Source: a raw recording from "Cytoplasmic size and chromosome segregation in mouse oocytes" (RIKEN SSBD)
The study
The authors artificially halve or double the cytoplasm of mouse oocytes, film controls alongside, and ask whether cytoplasmic size affects the spindle and the segregation of chromosomes in meiosis I.

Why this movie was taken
It is one of many recordings collected to compare oocytes of different cytoplasmic size. Whether this oocyte is halved, doubled or a control was not recorded. It was not chosen for what it shows and may be uneventful. Left panel: confocal fluorescence, a maximum projection of 11 planes 4 µm apart. The archive names no markers; green (EGFP channel) is probably spindle microtubules and magenta (mCherry channel) probably chromosomes, both inferred. Right panel: transmitted light, middle plane only. Field 53 µm, 0.119 µm per pixel. 161 frames about 5.17 min apart, 0 to 826.8 min; the stage at the first frame is not recorded. 34 frames are missing and black. Jumps of the whole field are probably the microscope re-centring. Images are smoothed, gamma 0.8, with fixed contrast per channel, so a weak channel may show mostly background; bleaching is uncorrected. The projection hides depth.

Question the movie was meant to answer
How do the spindle and chromosomes behave over time in an oocyte of a given cytoplasmic size, and when do any changes occur?

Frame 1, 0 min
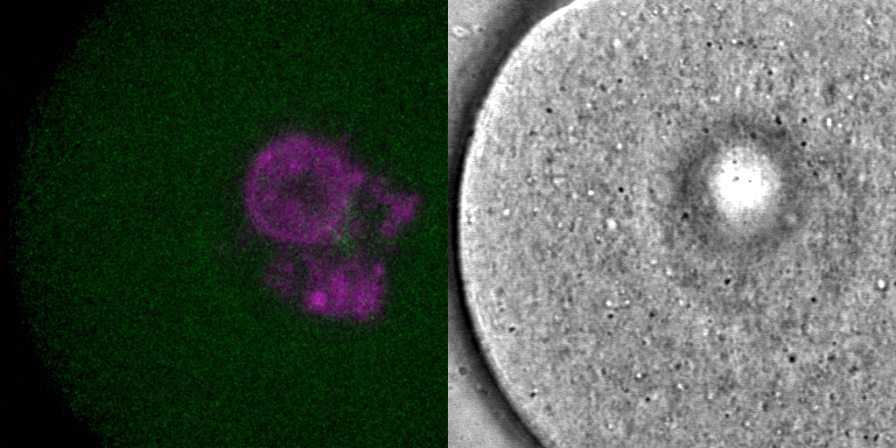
This mouse oocyte is still in prophase I, with its nucleus (germinal vesicle) apparently intact and no spindle yet. Its chromosome signal (inferred) forms a shell about 12 µm across, with clumps beside it. The shell sits where transmitted light shows a round, refractile body, most likely the nucleolus, which chromatin typically surrounds in fully grown oocytes. Transmitted light shows no clear nuclear outline at this level, but the probable microtubule marker is partly excluded from a round zone more than 20 µm across around the chromatin, as an intact nucleus would do. Within that zone lies one compact, slightly forked patch of the same marker, about 7 µm long and half again as bright as the cytoplasm. It is probably microtubules around an organising centre on the nuclear surface.

In other mouse oocytes, breakdown frees the condensed bivalents into the cytoplasm. Microtubules then assemble around them from many acentriolar organising centres and become bipolar over several hours. The chromosomes align, the spindle migrates to the cortex, and homologues separate as a small polar body is extruded.

Cytoplasm supplies spindle components and dilutes signals from the chromosomes, including the checkpoint signal that delays anaphase, so its volume could alter spindle size, shape and fidelity. The study tests this by halving or doubling it. This oocyte's treatment is unrecorded and only part of the cell is in view, so I cannot assign it to a group.

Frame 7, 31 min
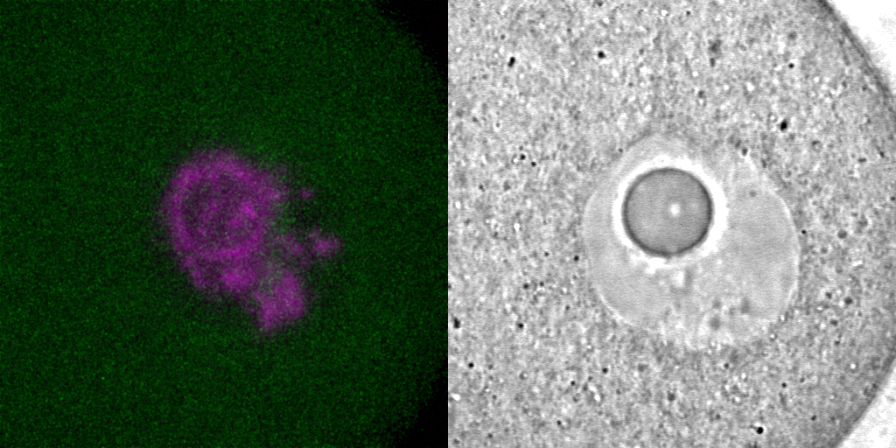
The oocyte is still in prophase I, and the probable microtubules at its nucleus are being drawn out into a ribbon. The compact patch seen at 0 min lengthens to about 9 µm by 5 min, 12 µm by 10 min and 14–15 µm by 16 min. By 26–31 min it is a thinner, uneven strand reaching most of the way across the nucleus. In other mouse oocytes, dynein anchored to the nuclear envelope stretches microtubule-organising centres into ribbons with microtubules alongside, before breakdown (PMC4501430). The same process would fit here, although the projection cannot prove that the strand lies on the envelope.

From 5 min the nucleus (germinal vesicle) is plain to see, about 25 µm across, clear and free of the granular cytoplasm, with a sharp nucleolus about 11 µm wide.

Chromatin rings the nucleolus, as in other fully grown oocytes, and the clumps beside it lie inside the nucleus. They sit closer to the shell by 26–31 min, perhaps through chromatin motion or condensation, though nuclear rotation in the projection would look similar. The nuclear outline is uneven and changes between frames, probably from cytoskeletal pushing, but cytoplasmic granules stay excluded, so the envelope is still a barrier.

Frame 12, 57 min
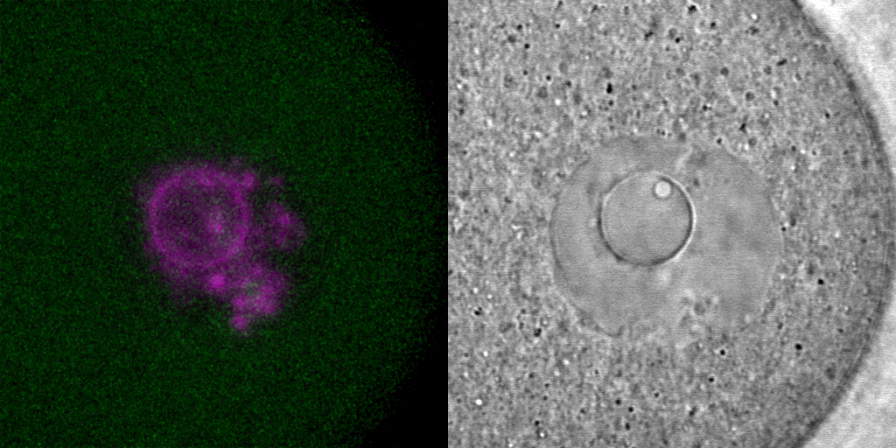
The oocyte remains in prophase I at 57 min, while its ribbon of probable microtubules reaches full length and begins to break up. The ribbon is about 19 µm long at 36 min and bends around the nucleolar side of the nucleus at 41 min. By 47 min it ends in a brighter patch, and by 57 min it is split into two main pieces. In other mouse oocytes, stretching on the envelope fragments the microtubule-organising centres before breakdown, giving many small ones that can be shared between two poles (PMC4501430). The end patch overlies small granules seen in transmitted light, which may be such a centre lying over or indenting the nucleus.

Cytoplasmic granules still stop at the edge of the nucleus, now about 27 µm across, and the nucleolus is intact, so the envelope has not broken down. The nuclear border keeps shifting between smooth and scalloped, consistent with continued cytoskeletal pushing.

Chromatin still rings the nucleolus. At 57 min the ring looks thinner and the clumps beside it more discrete, which could be early condensation, but rotation could alter the projection similarly. The small nucleolar cavity, central earlier, now lies near the nucleolar edge, so either the nucleolus turned or the cavity moved; a different focal level could contribute. No spindle has formed.

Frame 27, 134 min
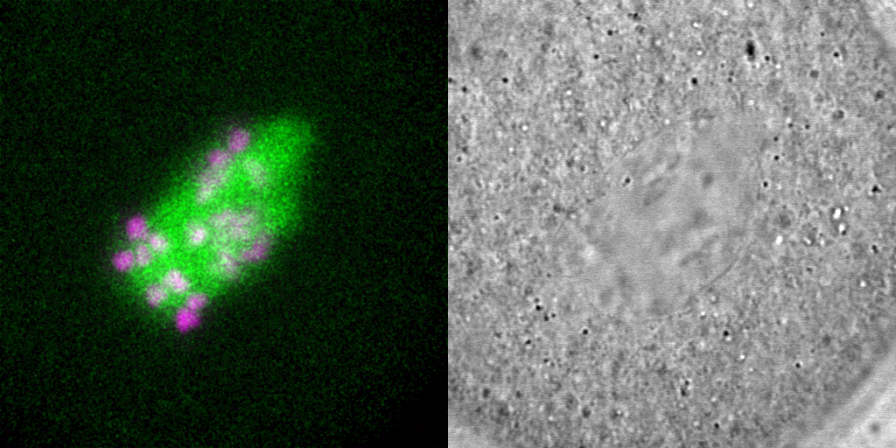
The oocyte has entered meiosis I and is building its spindle. Before breakdown the ribbon of probable microtubules gives way to smaller foci around the nucleus at 62–72 min. The nucleus and nucleolus are intact at 72 min, with the nucleolus now against the nuclear edge, but both are gone by 83 min, so envelope breakdown falls between these times. CDK1 activation probably drives this.

Freed chromatin compacts into a brighter tangle, then resolves into separate condensed bodies, probably bivalents. At 83 min probable microtubules grow from several separate foci around the chromatin, as expected of scattered acentriolar organising centres. They merge into one mass among the chromosomes by 93 min and a ball about 16–18 µm across by 109 min. Chromosomes ring its dense centre, resembling the prometaphase belt known from other mouse oocytes.

By 134 min the ball has become a granule-excluding mass about 29 by 15 µm. In other mouse oocytes an apolar ball elongates into a barrel through the antiparallel motor KIF11 (PMC12214816), though here a change in viewing angle may exaggerate the elongation. That is early for full bipolarity: the ends look blunt and the chromosomes, scattered with several at one end, are unaligned. The surrounding signal dims, consistent with subunit recruitment or bleaching.

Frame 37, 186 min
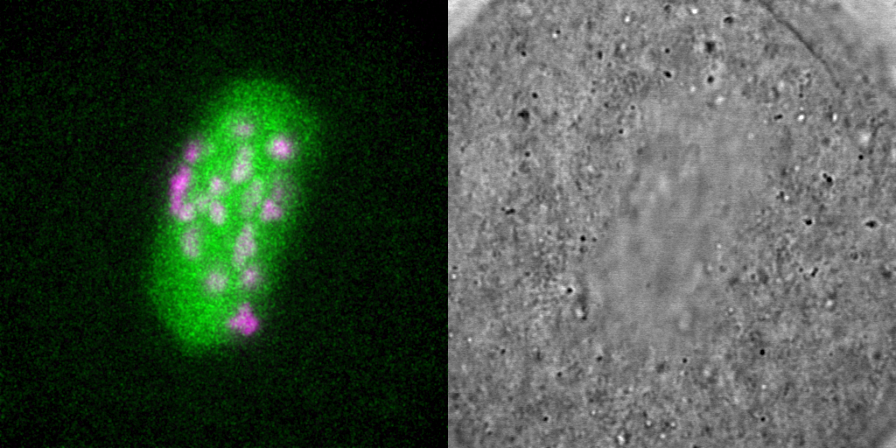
The oocyte has reached an elongated prometaphase spindle, but its chromosomes are not aligned. The microtubule array lengthens from about 29 to 37 µm by 150–155 min while narrowing, then becomes a broader, blunt-ended barrel of about 33 by 15 µm by 186 min. Kinesin-5 sorting of antiparallel microtubules probably drove the stretching; the later shortening could reflect a changing force balance or just tilt in depth. The elongation is sustained, so viewing angle alone is unlikely to explain the shape at 134 min. Ends on both sides suggest bipolarity, though pole organisation is unresolved.

Chromosomes are spread along the spindle's flanks and interior. By 186 min most lie away from the ends, hinting at early congression, while one cluster stays near one end. Several bodies are elongated along the spindle axis, perhaps bivalents being stretched by kinetochore or lateral microtubule attachments, but stable biorientation cannot be inferred.

The spindle axis turns by about 25°. In projection the spindle now lies within about 5 µm of the centre of the oocyte's outline. Its position in depth is unknown and the outline shifts, so migration cannot yet be judged.

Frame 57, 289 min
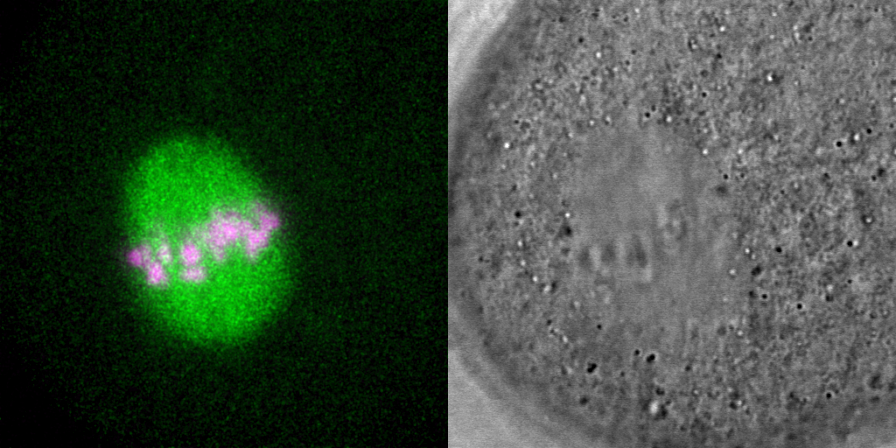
The oocyte has gathered its chromosomes into a rough metaphase plate while its spindle became shorter and wider. Chromosomes lie in a loose, oblique belt by 222 min. Progress is uneven: one lags toward a pole at 238 min, and several are displaced along the axis at 253 min. By 274 min they form a band across the middle, tighter at 289 min and roughly perpendicular to the axis. Repeated error correction of kinetochore attachments and chromokinesin pushing probably drive this; biorientation is unproven, and homologues have not separated.

The spindle shortens from about 33 to 30 µm by 222 min and to 26 µm by 274 min, reaching about 18 µm wide. Tilt alone would not widen it, so remodelling is likely, perhaps as bivalents under tension pull the poles inward. Its ends remain broad, as expected of acentriolar poles.

The spindle starts to leave the centre of the oocyte's outline, from within about 2–5 µm at 212–258 min to roughly 8 µm off-centre at 289 min. This may be the start of migration, but an oocyte rolling so that an off-centre spindle comes into side view would look the same.

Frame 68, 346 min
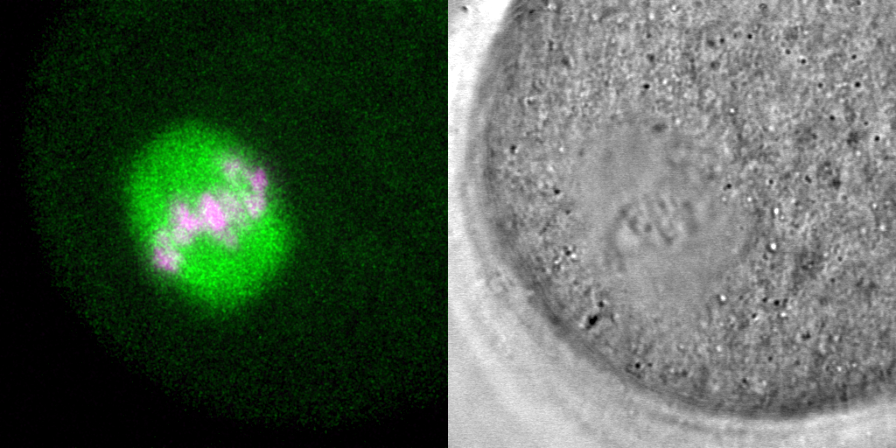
The oocyte remains in late prometaphase I, holding a metaphase-like plate while individual chromosomes still leave and rejoin it, and homologues have not separated. At 320 min one body sits roughly 4–5 µm toward a pole. By 326 min the belt's bulge on that side is shallower, and by 336 min the band is tighter there, with a fainter body off the opposite side. At 346 min the belt is looser and oblique again. Such excursions probably reflect unstable attachments being released and remade, which in other mouse oocytes lasts for hours, though projected tilt could mimic some of them. About 4.5 h after envelope breakdown, the lack of anaphase is unsurprising.

The spindle keeps shortening in projection, from about 25–26 to 22 µm, at a steady width of about 18 µm. Continued remodelling or a growing tilt in depth would each explain this. The plate and spindle axis swing together through about 40°, staying within roughly 15° of each other, so the spindle turns as one unit.

The spindle moves further off-centre, from about 8 to 13 µm in projection, and its gap to the nearest cortex narrows from about 10 to 8–9 µm. This is consistent with slow migration, though rolling of the oocyte is not excluded.

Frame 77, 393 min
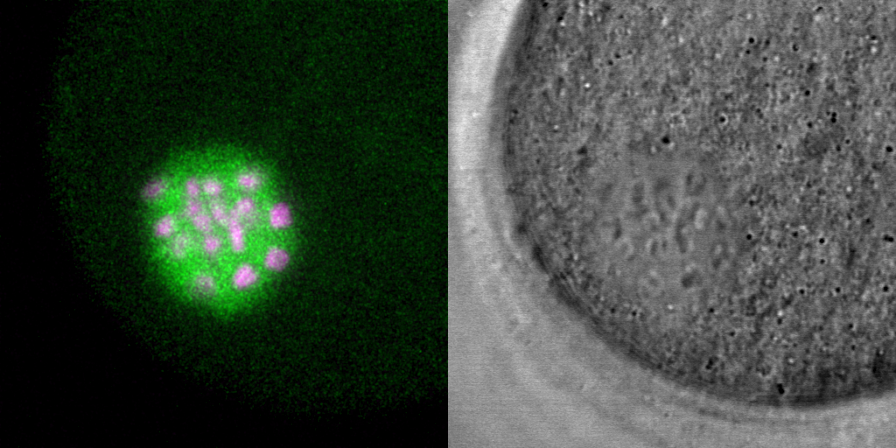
The oocyte is still in meiosis I with a single metaphase-like plate, but the spindle has probably turned in depth so that it is now seen strongly tilted, towards end-on. The chromosomes open from an oblique band at 346 min into a patch at 377 min and a filled disc about 15 µm across at 393 min, while the spindle outline shortens from 22 µm to about 20 µm and stays about 18 µm wide. Many bodies are also in focus together in the single transmitted plane, as a face-on plate would be. Collapse of the spindle with true chromosome scattering is less likely but not excluded.

I can distinguish about 16 bodies, which fits the mouse's 20 bivalents with some overlapping, rather than 40 separated homologues. Anaphase therefore looks unlikely, although early separation along depth would be hidden.

Actin-driven spindle rotation or turning of the whole oocyte could produce this, and the missing frames prevent a choice. The spindle is now about 17 µm from the centre of the oocyte's outline and about 6 µm from its edge, continuing its apparent move outward; movement in depth cannot be judged.

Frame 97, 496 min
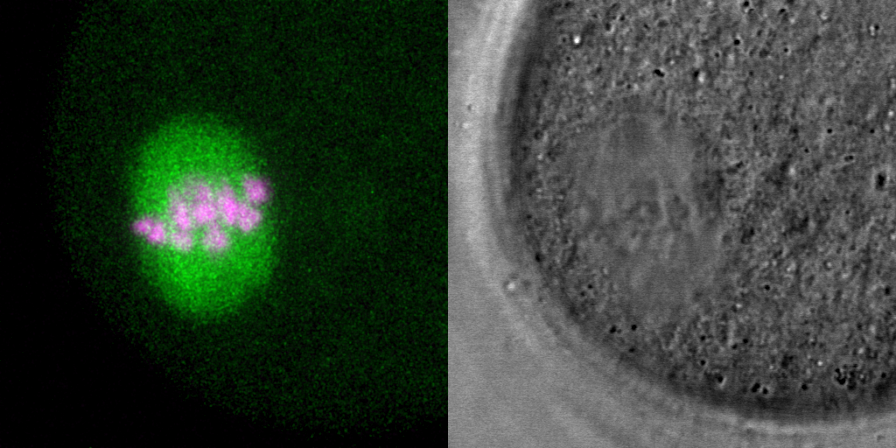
The oocyte is still in metaphase-like meiosis I, about 7 h after envelope breakdown, with homologues unseparated. Its spindle swings gradually back into side view, still partly tilted until about 450 min: the outline lengthens from 20 to about 24 µm while staying near 17–18 µm wide, and the chromosome disc closes into a band by 470 min. Recovering an elongated shape supports a turned spindle at 393 min rather than collapse and scattering. Spindle or whole-oocyte rotation could still be responsible.

Congression remains imperfect. At 429 min one body lies about 6 µm toward a pole and by 444 min is no longer isolated there, consistent with rejoining the plate. The band is compact at 481 min and oblique at 496 min, still 8–10 µm thick, with bodies at the spindle's edges. Faint pole-to-pole streaks near the chromosomes in transmitted light, clearest at 481 min, may be bundled microtubules; in other mouse oocytes, stable kinetochore fibres form late in meiosis I.

The spindle is clearly off-centre, about 18 µm from the middle of the oocyte's outline, with one flank and the adjoining pole facing the nearest cortex about 6 µm away. This fits a spindle that has largely migrated, though no pole points at the cortex and no polar body is in view. Anaphase at this stage is not overdue.

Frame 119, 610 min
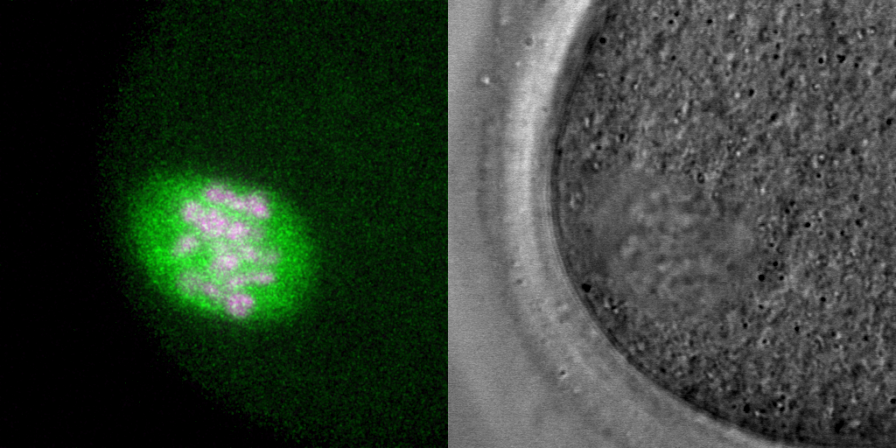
The oocyte's spindle has come close to the cortex and begun to turn one pole towards it, the first clear sign of polar positioning for an asymmetric division. The gap from the spindle's nearest part to the cell edge narrows from about 6 µm at 496 min to 4–5 µm by 563 min and under 3 µm by 584–610 min. The axis turns about 55°, mostly after 553 min. A round cell's edge cannot reveal whether the cell turned too, but the spindle keeps nearly the same position around the oocyte's outline, so in-plane spinning of the whole cell does not explain the turn. Rolling in depth could mimic part of the approach. In other mouse oocytes, F-actin drives this migration, probably here too.

Bivalents look stretched along the axis at 532 min, consistent with kinetochore tension, while one body stays isolated at the spindle's flank through 574 min. The plate then opens into an open patch at 589 min and spaced, axially elongated bodies about 12 µm deep at 610 min. Plate tilt probably contributes. Incipient homologue separation is possible, but I see no two sets, spindle elongation (still 22–25 µm) or polar body, about 9 h after envelope breakdown.

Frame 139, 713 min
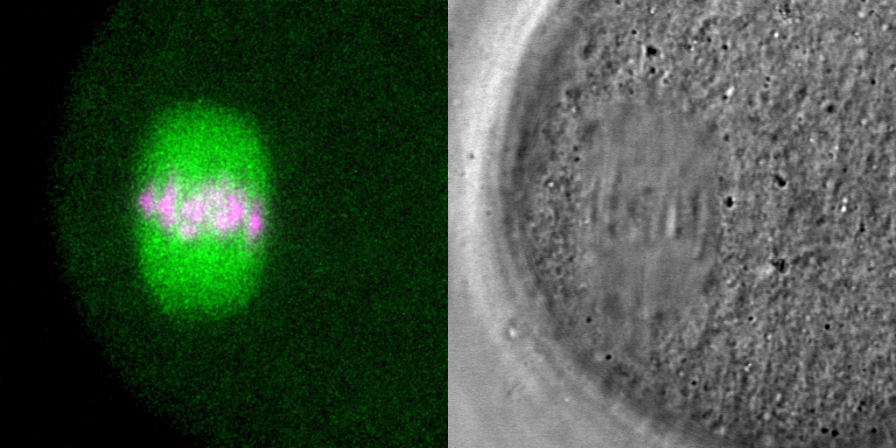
The oocyte is still in metaphase I about 10.5 h after envelope breakdown, with its most orderly plate so far and homologues unseparated. At 615–625 min the spindle shortens to a rounder outline about 20 µm across and the bivalents spread into a filled patch, so it is seen strongly tilted. It then returns to side view by 698–713 min, about 25 by 16 µm, with chromosomes in a band 7–8 µm thick. The spread bodies at 610 min were therefore mainly plate tilt, not early separation. Axial streaks through the plate in transmitted light fit bundled kinetochore fibres under tension.

Polar positioning was reached only briefly. At 620–636 min one end points almost straight at the nearest cortex, 2–4 µm away. Instead of staying there, the axis keeps turning the same way, so by 713 min it has swung through nearly half a turn since 543 min and the spindle's two ends have probably changed places. A flank again faces the cortex, now about 8 µm away. The spindle stays on the same side of the oocyte throughout, so the turn is not in-plane spinning of the whole cell. Actin-driven spindle rotation, or the oocyte rolling in depth, remains possible.

In many other mouse oocytes anaphase would have begun by now, so checkpoint delay, slow maturation or imaging stress are possible causes.

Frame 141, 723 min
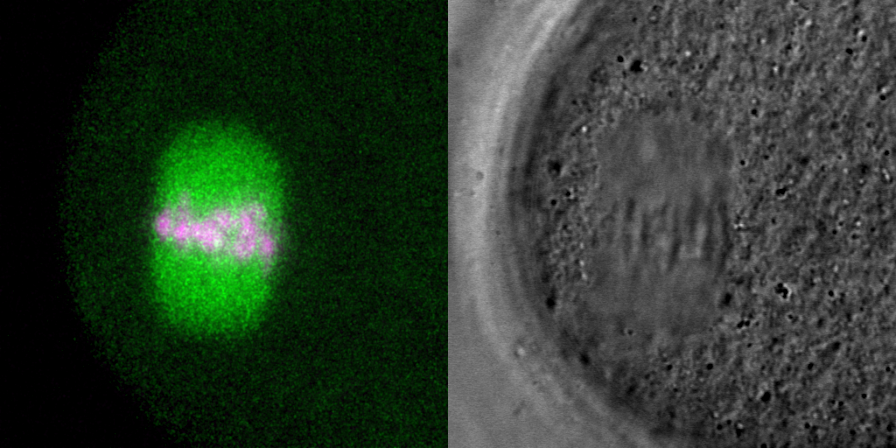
The oocyte is still holding in metaphase I, about 10.8 h after envelope breakdown, with no sign that anaphase has started. The spindle remains about 26 by 16 µm and the chromosomes still form one band 7–8 µm thick across its middle. Individual bodies shift slightly within the band, but no gap opens along the axis to suggest that homologues are parting.

In transmitted light, several short streaks now cross the plate parallel to the axis, more of them than at 713 min. They could be stretched bivalents or their kinetochore fibres, and either would fit chromosomes under tension from both poles, although a slightly different focal level could also reveal them. Such a steady, aligned plate suggests balanced forces, but it cannot show whether the checkpoint has been satisfied.

The spindle and cell edge shift together, leaving a flank still about 9 µm from the cortex, so this is not migration.

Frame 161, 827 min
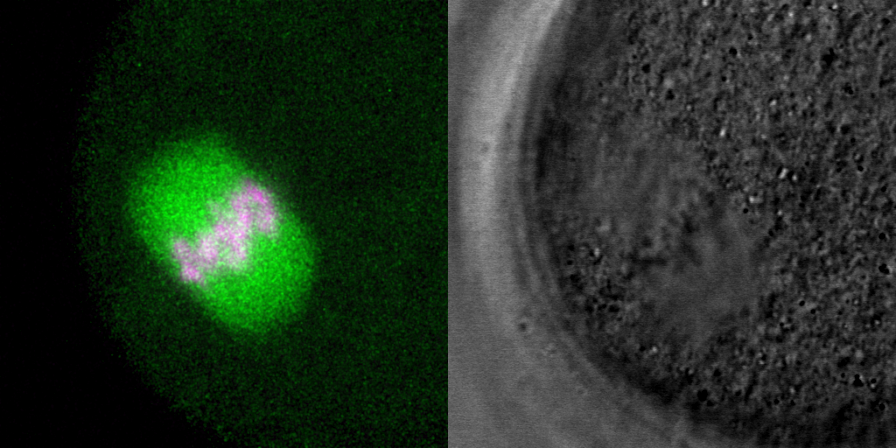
The oocyte ends the recording still in metaphase I, about 12.5 h after envelope breakdown, with homologues unseparated and no polar body in view. The spindle keeps its two-ended shape, about 24–26 by 16–17 µm. The plate first tightens, becoming its thinnest and straightest at 749–754 min, about 15% thinner than at 713 min, which fits bivalents well balanced between the poles. The order does not last: at 780–801 min an elongated body trails from one edge of the plate along the spindle's flank, the whole plate broadens by 796–816 min, and it narrows again by 827 min without splitting into two sets. This is probably tilt or chromosome oscillation rather than the start of anaphase.

The spindle axis turns by roughly 45°, continuing in the direction of the earlier turn and bringing one pole obliquely towards the cortex as the gap narrows from about 8 to 6 µm. The spindle keeps its place relative to the oocyte's outline, so it is not simply carried round with the cell in the plane of view. Actin-driven spindle rotation could explain this, but the earlier approach reversed and the oocyte may be rolling in depth, so lasting polar positioning is unproven.

Sustained checkpoint signalling from poorly attached bivalents, weak APC/C activation or imaging stress could each hold anaphase back. Without the treatment group, the delay cannot be linked to cytoplasmic size.

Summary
In mouse oocytes, condensed bivalents help acentriolar microtubules organise into a bipolar spindle, which must align them before homologues separate. This oocyte began in prophase I, with chromatin around the nucleolus inside an intact nucleus. A patch of probable microtubules at the nucleus stretched from about 7 to 19 µm by 36 min, then broke into foci by 57–72 min. The envelope broke down between 72 and 83 min, probably driven by CDK1. The freed chromatin resolved into separate bodies, while several microtubule foci merged into a ball by 109 min and an elongated array by 134 min. The spindle reached about 37 µm at 150–155 min, then shortened and widened to about 26 by 18 µm by 274 min as the chromosomes gathered into a plate. Kinetochore tension and motor forces probably drove both changes. Individual chromosomes kept straying. In projection the spindle moved from near the oocyte's centre to about 18 µm off-centre by 444–496 min, tilting strongly at 393 min. It came within 3 µm of the cortex at 584–625 min with one end pointing at it by 620 min, then kept turning, through nearly half a turn between 543 and 713 min, as the gap reopened to about 8 µm. At 827 min homologues remained together, about 12.5 h after breakdown, with no polar body in view.

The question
The movie answers this partly. It clearly times envelope breakdown (72–83 min), spindle assembly (83–134 min), elongation (150–155 min) and rough alignment with shortening (222–289 min). Frames at 320 and 429 min show chromosomes away from the plate; those at 749–754 min show the most orderly plate, and 827 min shows one plate still unsplit. Segregation accuracy cannot be assessed because no anaphase was recorded. The spindle approaches the cortex gradually between about 289 and 625 min and then draws back; rolling of the oocyte, depth and a partial view leave open how much is true migration. Missing frames limit timing. Marker identities are inferred, and with the treatment unrecorded, nothing here can be attributed to cytoplasmic size.

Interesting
First, the spindle overshoots its later length, then shortens by roughly 30% and widens as chromosomes align. Biorienting bivalents may pull the poles inward. I am fairly sure of the shape change, not its cause; three-dimensional measurement and weakening kinetochore attachments or kinesin-5 would test it.

Second, metaphase persists despite an orderly plate at 713–765 min. Three other oocytes in this set, treatments also unrecorded, separated their homologues; in the two whose breakdown was filmed this came about 8 and 9 h later. Here the spindle also reached the cortex, pointed at it and turned away. A few poorly attached bivalents, weak APC/C activation or light damage could hold anaphase back. The absence of visible anaphase is clear; calling it an arrest is less certain. Imaging Mad2 and securin, inhibiting Mps1 and comparing unilluminated siblings would separate these.

Third, before breakdown the probable microtubules form a ribbon across the nucleus that lengthens and fragments, while the nuclear border alternates between smooth and scalloped. In other mouse oocytes dynein stretches microtubule-organising centres on the envelope in this way, preparing them to be shared between two poles (PMC4501430). I am sure of the stretching and fairly sure of the fragmentation, but not that the ribbon lies on the envelope or deforms it. Three-dimensional imaging with envelope and organising-centre markers, with and without dynein or microtubule inhibitors, would test this.

